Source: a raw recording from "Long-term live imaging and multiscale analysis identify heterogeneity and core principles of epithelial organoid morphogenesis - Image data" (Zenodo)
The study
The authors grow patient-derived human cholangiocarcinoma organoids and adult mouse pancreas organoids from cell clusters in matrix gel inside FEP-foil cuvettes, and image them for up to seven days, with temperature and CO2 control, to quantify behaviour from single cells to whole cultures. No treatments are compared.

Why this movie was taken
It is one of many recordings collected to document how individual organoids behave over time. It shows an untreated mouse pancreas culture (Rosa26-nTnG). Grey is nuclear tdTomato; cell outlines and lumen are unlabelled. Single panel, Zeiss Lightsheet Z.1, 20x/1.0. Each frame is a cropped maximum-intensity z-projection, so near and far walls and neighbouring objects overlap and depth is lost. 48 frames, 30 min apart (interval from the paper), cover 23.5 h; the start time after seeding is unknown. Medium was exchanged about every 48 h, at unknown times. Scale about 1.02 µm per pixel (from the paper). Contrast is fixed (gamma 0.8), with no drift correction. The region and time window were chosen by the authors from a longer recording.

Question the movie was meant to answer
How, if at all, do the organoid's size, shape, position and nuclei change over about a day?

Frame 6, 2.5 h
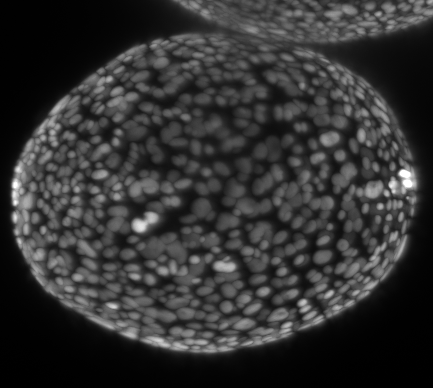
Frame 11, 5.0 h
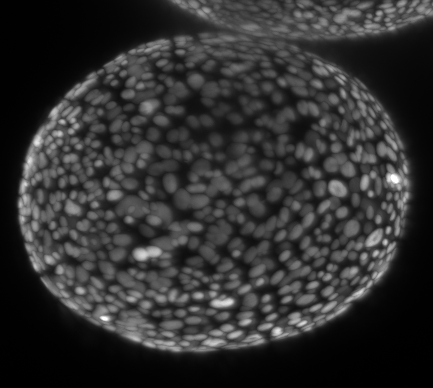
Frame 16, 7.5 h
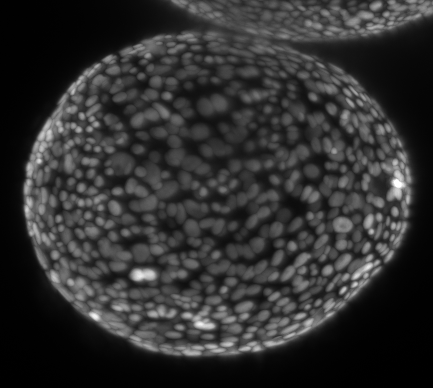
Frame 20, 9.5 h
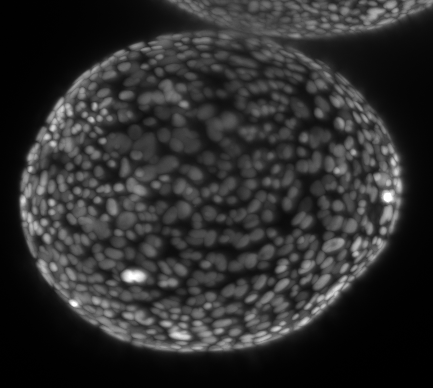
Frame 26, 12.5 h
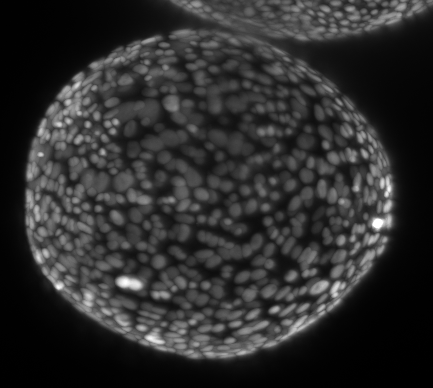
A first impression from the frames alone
A second layer of nuclei, probably the far wall, moves opposite to the visible face and still moves quickly when the face near the pair is almost still. Seen: groups of large dim nuclei move toward the neighbour at roughly 15-20 µm/h from about 2 to 6 h while the bright pair moves away from it. A similar dim group near the slower end moves toward the neighbour at about 12-15 µm/h from about 8 to 12 h, when the pair barely moves. Speeds are rough estimates from the contact sheets. The notes follow mainly the brighter layer. Inference: the first opposition is what a closed shell turning about its long axis should show, and it argues against gel or stage drift. The later difference supports a tilted axis: the near pole lies by the pair, so far-wall cells behind it should still move fast in the direction of the spin. The opposite pole should then lie on the far wall, toward the neighbour and the cluster end. This could test the tilt with existing data. It also warns that the dim giant nuclei may only look large because they are out of focus.

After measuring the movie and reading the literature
Far wall of a spinning organoid seen through
In one slowly turning mouse pancreas organoid, a dimmer second layer of nuclei moves opposite to the bright layer, as expected if it is the back wall of the same hollow shell, although depth was not measured.

A pancreas organoid of this kind is a hollow ball, and this movie flattens it, so front and back walls lie on top of each other. The first reader noticed large dim nuclei going the opposite way to the bright ones, and took them for the back wall of a shell spinning about a tilted axis. The decisive test, depth in the z-stacks, cannot be run here.

What is seen: four of four dim giants that were followed move toward the neighbour. From 2 to 6 h two of them go at 17 and 21 µm/h while the bright pair goes away at about 10.5 µm/h. From 8 to 12 h all four move at 10-17 µm/h while the pair almost stops. Two are the same cells seen earlier, and they cross the pair in projection.

Ordinary-sized nuclei do it too. In the early hours 13 of 29 tracks that do not fit the near wall match the far-wall velocity predicted from it, against 0-1 in turned directions. At 8-12 h the count is 17 of 45 against 0-10, and at 13-15 h the test no longer tells directions apart.

What is inferred: fitted separately, the two early layers give nearly the same rotation, 6.7 and 6.2 deg/h, tilted about 30 deg out of the image. The near fit also predicts the giants and the pair to within about 5 µm/h. One pole lies at the left, some 70-105 px from the pair rather than on it; the other lies behind, at the right. At 8-12 h one rigid axis fails: the far layer fits 5.5 and the near 3.5 deg/h, and the giants outrun the prediction. The fit also depends on holding the organoid's centre fixed; letting it drift gave a different answer.

Projection explains why both walls appear together, and can fake large nuclei by overlap. It cannot by itself produce steady opposed motion. The giants look truly large, but only three were measured. The authors chose this excerpt, so it says nothing about how common the behaviour is.

In other movies support is thin. mPO_08 shows opposed neighbours while moving fast, without an axis fit; mPO_07 moves too slowly for the criterion.

The source paper reports uniform rotation of the pancreas monolayer. The nearest opened paper, PMC10039078, describes opposite motion on opposite sides and occasional axis reorientation. The finding is useful for reading this movie but biologically expected. Whether the axis really moved is open.

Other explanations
(1) Cells sliding past each other within one sheet: 4%. Against: A1/A2 overlap the bright pair in projection, and one near-layer fit predicts the opposing velocities in frames 5-13. Needs depth to exclude; not available.

(2) Stage or gel drift or focus change: under 2%. Drift moves both layers alike; they oppose each other and the centre moves under 1 µm/h.

(3) Tracking aliasing between similar nuclei: 4% for the early finding, perhaps 20% for ordinary-sized late tracks. Early turned-direction controls argue against it; late controls do so weakly and frames 27-30 not at all. The giants were followed individually.

(4) Another organoid or loose lumen cells behind, not the far wall: about 5%. Early agreement of separate axis fits argues against; no z-stack excludes it.

(5) Non-rigid rotation at 8-12 h (far wall faster, or axis changing within the window), as an addition: about 30%. Far-only 5.5 vs near-only 3.5 deg/h and faster giants support it; selection, assumed depth and shape error could also produce it.

(6) Giants only look large through defocus or merging of overlapped nuclei in the projection: about 30%. Similar edge steepness at nearly twice the radius argues against, but only 3 nuclei were measured and overlapping neighbours can set the steepest edge.

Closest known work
Nearest opened: PMC10039078 (passages read), rotating spherical tissues with 3D tracking. Cells on opposite sides move in opposite directions, as rigid rotation predicts; the axis is 'commonly stable, but undergoes random reorientations', with velocity waves on top. Same: far-side opposition and single-axis rotation. Differs: other tissue, true 3D data.

PMC7903752 (passages read): same dataset; reports uniform monolayer rotation of an mPO by 3D tracking. Differs: no axis or two-wall analysis in the passages read.

Left as new: only the two-wall reading and approximate axis of this one recording; not a new phenomenon.

Tan et al. 2022 bioRxiv 'Emergent chirality in active solid rotation of pancreas spheres': cited in PMC10039078; not found by search, not opened. By title the closest system; a lead only.

PMC6514079 (not opened; abstract opening only): rotation of most chicken intestinal organoids that did not migrate far.

PMC7373425 (opened): light-sheet tracking of mammary acini; no match for rotation.

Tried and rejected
Joint two-layer correlation fit with free drift and depth terms: both layers collapsed onto the near flow; its near-only mirror test also showed no far peak except a faint bump in frames 9-13. Detection-and-link trackers: 10-23 tracks, 0 early and 0-1 late opposite movers; they missed giants plainly visible by eye, so not counted as negatives. Masked second-peak correlation: frames 13-21 no better than shuffled maps; frames 21-31 slightly above but with a mainly leftward flow that does not match the far wall. Rotation fit with free translation and strain: split the early near layer in two and gave a 13 µm/h drift although the outline is nearly still; replaced by the outline-anchored fit, which is a modelling choice. No calls remain for depth-axis sensitivity, an mPO_08 axis fit, or a speed-scaled opposition measure for mPO_07.

